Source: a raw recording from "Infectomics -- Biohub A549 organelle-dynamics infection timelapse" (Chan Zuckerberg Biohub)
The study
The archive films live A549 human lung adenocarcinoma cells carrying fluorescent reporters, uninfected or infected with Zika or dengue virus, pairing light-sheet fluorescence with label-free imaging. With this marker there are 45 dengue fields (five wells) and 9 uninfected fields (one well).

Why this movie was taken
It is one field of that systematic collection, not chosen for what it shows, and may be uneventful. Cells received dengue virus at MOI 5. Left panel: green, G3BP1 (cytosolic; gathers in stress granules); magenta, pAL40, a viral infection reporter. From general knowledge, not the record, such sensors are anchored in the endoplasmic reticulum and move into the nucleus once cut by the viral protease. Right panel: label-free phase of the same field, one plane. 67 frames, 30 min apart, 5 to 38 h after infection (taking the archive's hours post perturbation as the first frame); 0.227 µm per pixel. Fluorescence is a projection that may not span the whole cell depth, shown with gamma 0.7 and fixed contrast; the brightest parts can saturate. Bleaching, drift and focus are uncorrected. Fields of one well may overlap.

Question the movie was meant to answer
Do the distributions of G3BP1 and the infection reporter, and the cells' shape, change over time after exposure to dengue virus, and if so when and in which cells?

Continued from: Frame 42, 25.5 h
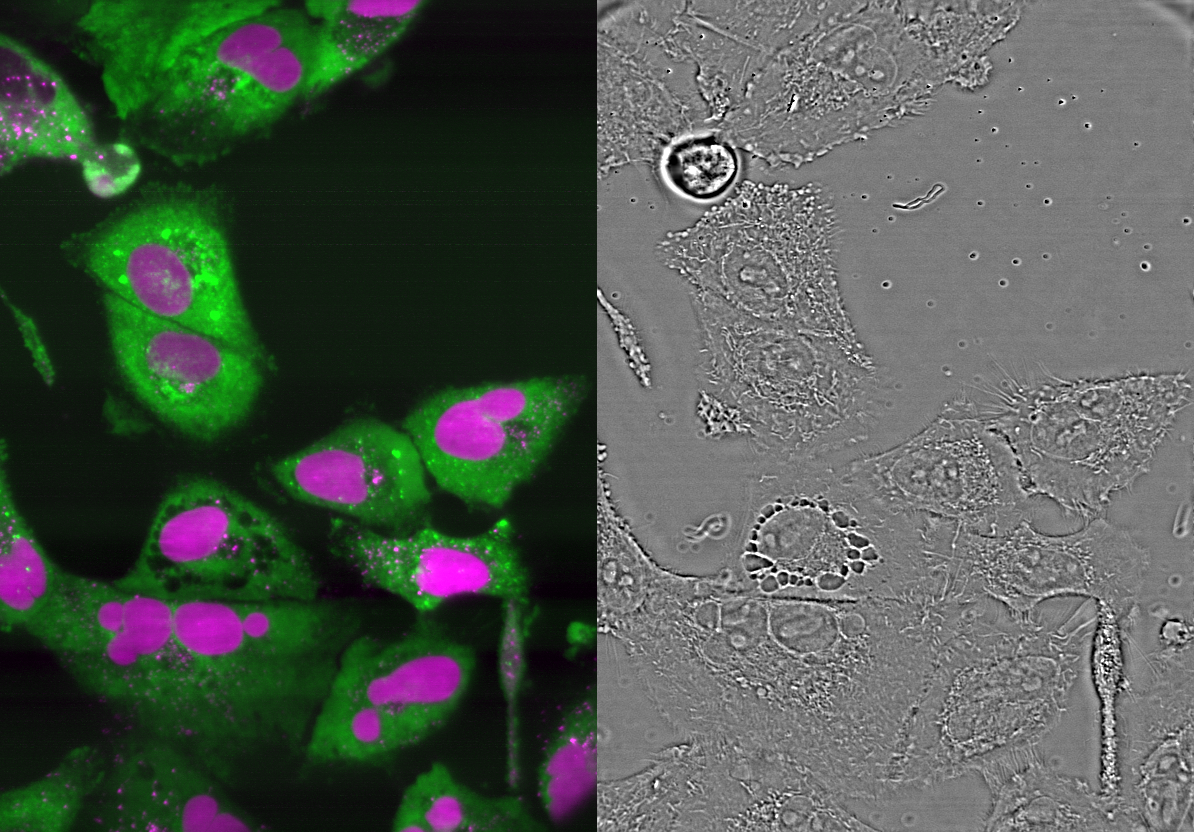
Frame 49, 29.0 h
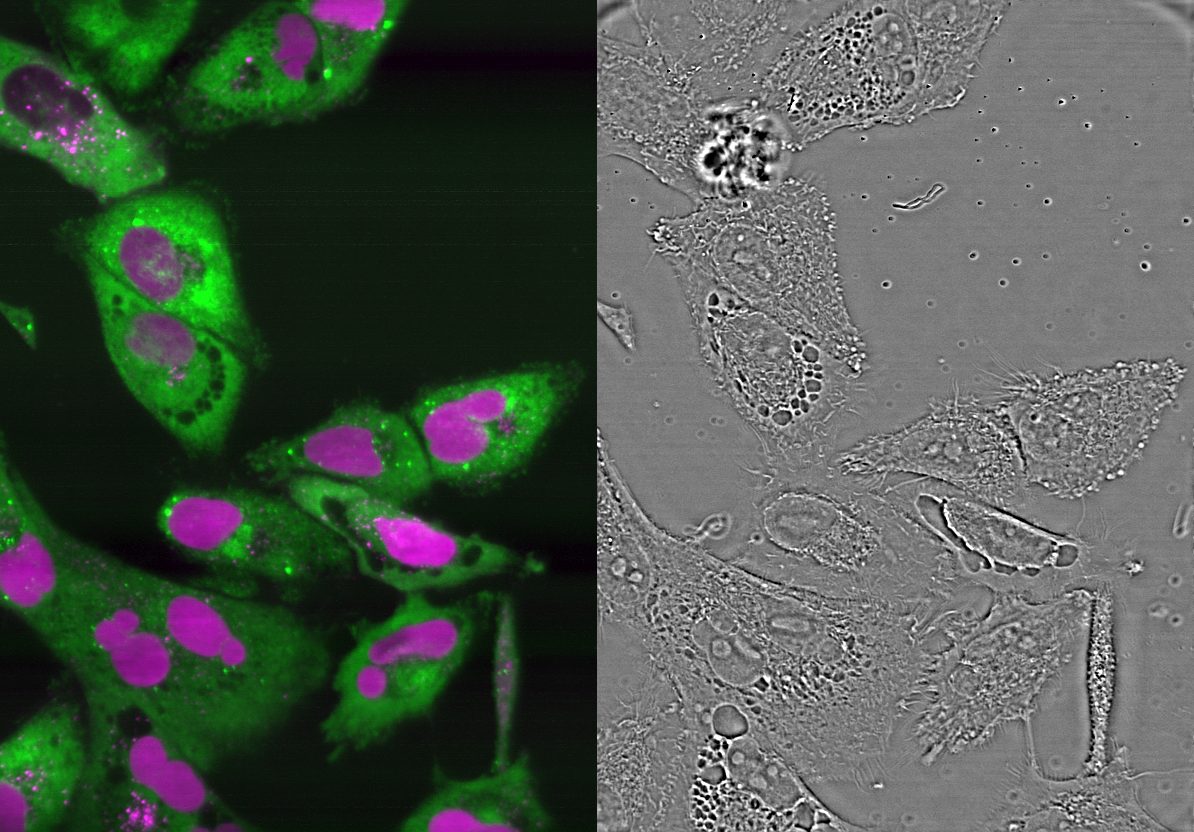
Vacuolation is now spreading through the infected field as a reversible response rather than a sign of one failing cell. In the cell above the giant cell, the vacuoles fuse into fewer, larger chambers by 27 h, mostly collapse by 28 h and are gone by 29 h. New ones appear in the strongly pAL40-positive daughter by 28 h, merging into long chambers along its nucleus, then in the bright pair's lower partner, a top cell and a cell below the giant cell. The giant cell also becomes foamy from 28 h, and at the same time condenses fine G3BP1 bodies in a second, weaker round about six hours after its first; they are fading by 29 h. Endolysosomal or ER fluid imbalance, perhaps driven by infection, is likely.

The recovering cell condenses G3BP1 as its vacuoles collapse, the order seen in its sister. The daughter reverses it, losing its granules by 27 h before vacuolating, and in the giant cell the two coincide, so the link is not a fixed sequence.

In the fanning neighbour, the small nuclear body drops to about a third of the main nucleus's pAL40 at 27 h and refills by 29 h, favouring repeated rupture and repair. The dead cell fragments and loses its remaining G3BP1, probably through membrane failure.

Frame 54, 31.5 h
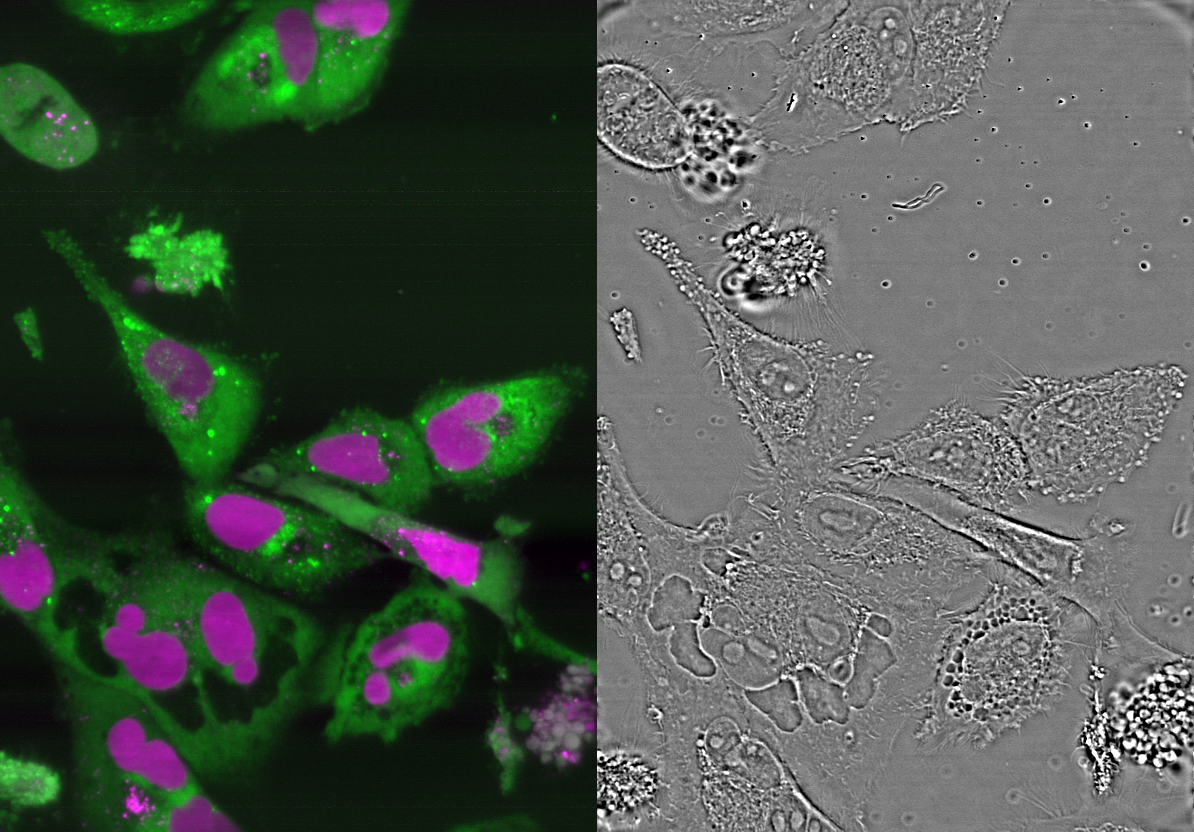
Cell death is now spreading through the infected field. A pAL40-positive cell at the right edge breaks into a blebbing cluster by 30 h, and another at the field's lower edge collapses similarly by 30.5 h. In the bright pair's upper partner, the perinuclear G3BP1 mass gives way to many discrete bodies by 29.5 h; the cell retracts into spikes at 31 h and by 31.5 h is a blebbing cluster with its pAL40-filled nucleus lost. Apoptosis is likely; prolonged translational arrest may contribute, but granules preceding death do not prove they caused it.

The lower partner stays spread. Its vacuoles vanish by 30 h, then G3BP1 condenses into discrete bodies by 30.5 h, some fifteen hours after its first round and after only a perinuclear patch in between. The strongly pAL40-positive daughter's vacuoles also collapse, but its G3BP1 stays smooth, so granules need not follow. The giant cell's foam fuses into large angular chambers while its nuclei retain pAL40, and the fanning neighbour begins vacuolating.

The upper-left cell, with little nuclear pAL40, rounds up by 31.5 h; G3BP1 fills the former nuclear space except for a dark band, probably a metaphase plate.

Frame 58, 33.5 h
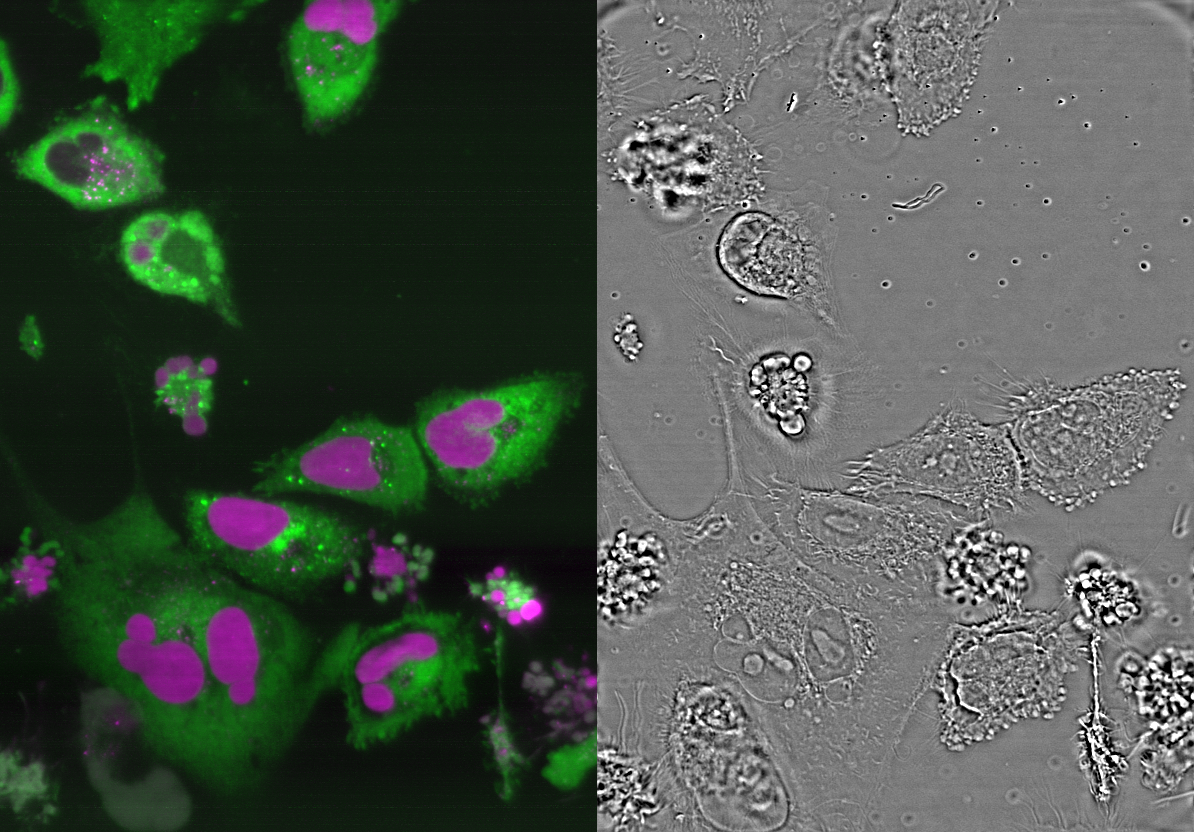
Infected cells are now dying quickly, by at least two routes. The bright pair's lower partner is still spread with granules at 32.5 h but is a blebbing, pAL40-fragmented cluster by 33 h. The strongly pAL40-positive daughter collapses by 32.5 h with smooth G3BP1, so visible granules need not precede death. Both look apoptotic, as does the left-edge cell at 33.5 h. The cell below the giant cell instead swells and loses most soluble G3BP1 and nuclear pAL40 within half an hour at 33 h, suggesting lytic membrane failure; one top cell also retracts and fades.

The upper partner stops blebbing and becomes a smooth, rounded cell that retains bright G3BP1, so its membrane probably holds for now, though recovery is unproven.

The giant cell's chambers shrink and vanish by 33 h while its nuclei retain pAL40, and the fanning neighbour largely loses its vacuoles. Vacuolation thus remains reversible even this late. The upper-left mitosis yields two daughters by 32 h, the fully visible one with a pAL40-poor nucleus.

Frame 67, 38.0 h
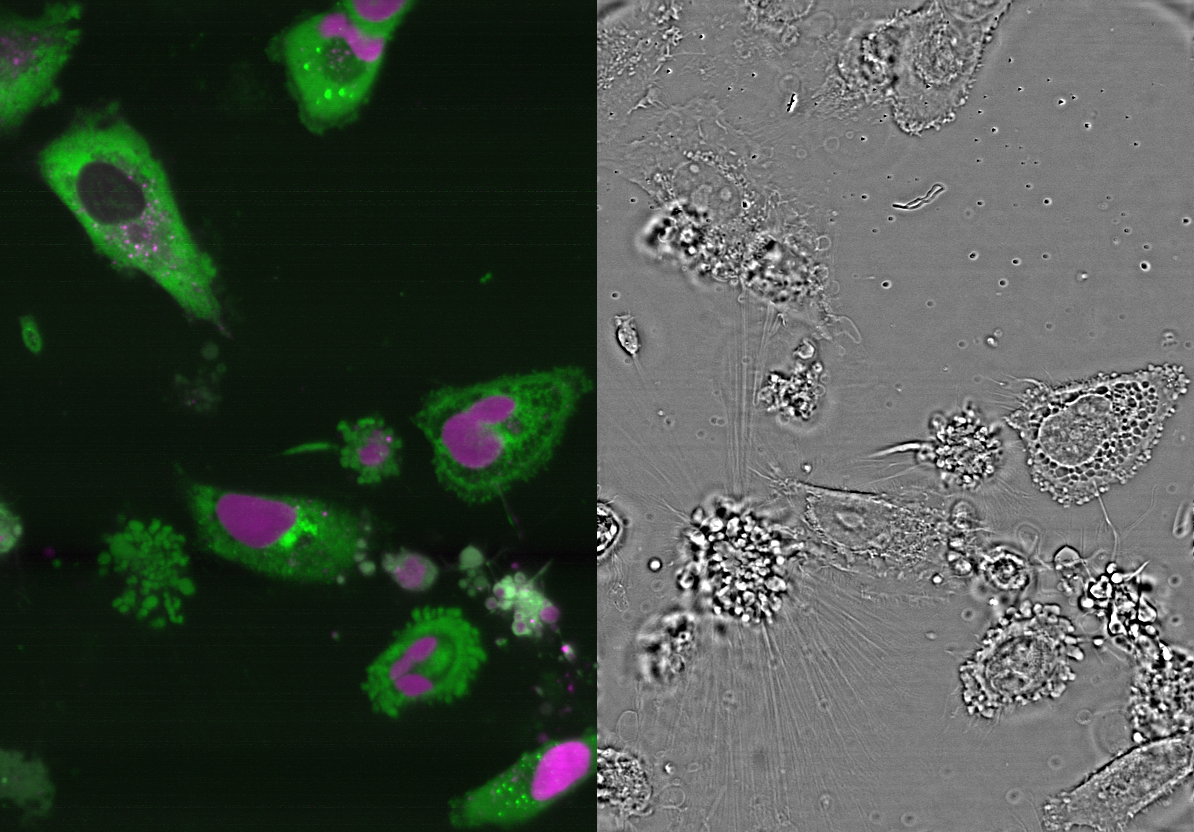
Dengue-exposed cells keep dying, and even the giant cell is lost. It holds smooth G3BP1 until 36 h while pulling in the side facing its right-hand neighbour. G3BP1 then condenses into fine bodies by 36.5 h, a third round about eight hours after its second. These still fill a spread cell at 37.5 h, yet by 38 h it is a blebbing cluster ringed by long retraction fibres, so collapse takes half an hour or less. Its nuclear pAL40 is no longer visible, consistent with apoptosis and nuclear breakdown. Above it, a cell that carried sparse granules for hours collapses similarly between 37.5 and 38 h, whereas the touching cell is filling with vacuoles. The fanning neighbour contracts into a compact cell with a knobbed margin but keeps its G3BP1 and nuclear pAL40.

The bright pair's upper partner swells and loses G3BP1 by 35 h, so its membrane finally fails. The lower partner's fragments fade by 36 h, probably secondary lysis.

Granules do not predict immediate death: the cell just above the giant cell keeps a bright perinuclear G3BP1 mass and stays spread. The pAL40-poor upper-left daughter spreads and elongates with smooth G3BP1, suggesting that low protease activity favours survival, though few cells support this.

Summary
These A549 cells appear to pass from silent infection to stress and death, each on its own schedule. At 5 h pAL40 is mostly punctate, with faint ER-like haze and nuclear rims, and nuclei are dark. Nuclei fill from about 8 to 12 h and approach saturation by 18 h, as expected if dengue protease frees the reporter for nuclear import. Infection does not at first block division: strongly positive cells divide at 12.5–13.5 h and 18.5–19.5 h, with pAL40 dispersing and then refilling daughter nuclei.

G3BP1 stays smooth until 15 h, when one cell condenses it into stress granules that dissolve by 17 h. Others follow asynchronously, some repeatedly, probably through eIF2α-dependent stalling and recovery of translation. Reversible vacuolation begins at 21.5 h, reaches two sister cells 3.5 h apart, and is widespread by 29 h. One cell dies at 22.5 h and many from about 30 h, mostly by apoptosis-like blebbing, others by swelling and loss of cytosol. By 38 h the giant cell is blebbing, while a pAL40-poor daughter remains spread.

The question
Largely answered. All three readouts change. pAL40 moves into most nuclei from about 8–12 h (compare 5 and 14 h), more weakly in the bright pair and little in the upper-left cell. G3BP1 first condenses at 15 h in the bright pair's lower partner, at 16.5 h in the top cell, in the upper partner at 18 h, in further strongly positive cells from 21.5 h and in the giant cell at 22 h; the 20.5 and 25.5 h frames show granules. Shape changes most through vacuolation (25.5 h) and collapse (22.5 h, then 30–38 h). Three uninfected fields from one well of the archive show none of this programme in the frames compared: nuclei stay darker than cytoplasm to 38 h, bright G3BP1 bodies become rarer or stay scarce, perinuclear vacuoles are absent, and cells divide and crowd together with only an isolated death. A second dengue well shows nuclear filling, granules, vacuoles and deaths. Infection is therefore the likely cause, although no viral protein or RNA is stained, one control well is few, and reporter saturation hides later differences.

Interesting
First, vacuoles excluding both markers swell around nuclei, merge and vanish within about two to five hours. They could be endolysosomes or ER with disturbed fluid balance. Reversibility is clear in several cells and their absence from uninfected fields points to infection; identity is uncertain. LAMP1 and ER markers, fluid-phase dextran and PIKfyve or V-ATPase inhibitors would test this.

Second, stress granules recur: the giant cell forms them at 22, 28 and 36.5 h, and the lobed-nucleus cell at 21.5 and 25.5 h, suggesting repeated translational arrest. This is notable because other work finds granules absent in dengue-infected cells (PMC6613768), while hepatitis C cycles them (PMC4996823). I am fairly confident of recurrence, but not of mechanism or regular cycling. An eIF2α-stress reporter, puromycin labelling, PKR knockout and ISRIB would test it.

Third, the small nuclear body of the fanning neighbour loses pAL40 and refills at least three times (14.5, 19 and 27 h) while the main nucleus stays full, perhaps through rupture and repair. Micronuclear rupture is generally irreversible (PMC11445188), so a lobe joined to the nucleus is possible. Confidence in the cause is low, since it is one cell. Live imaging of cGAS, BAF or an ESCRT-III marker would show ruptures, and their possible contribution to innate sensing.

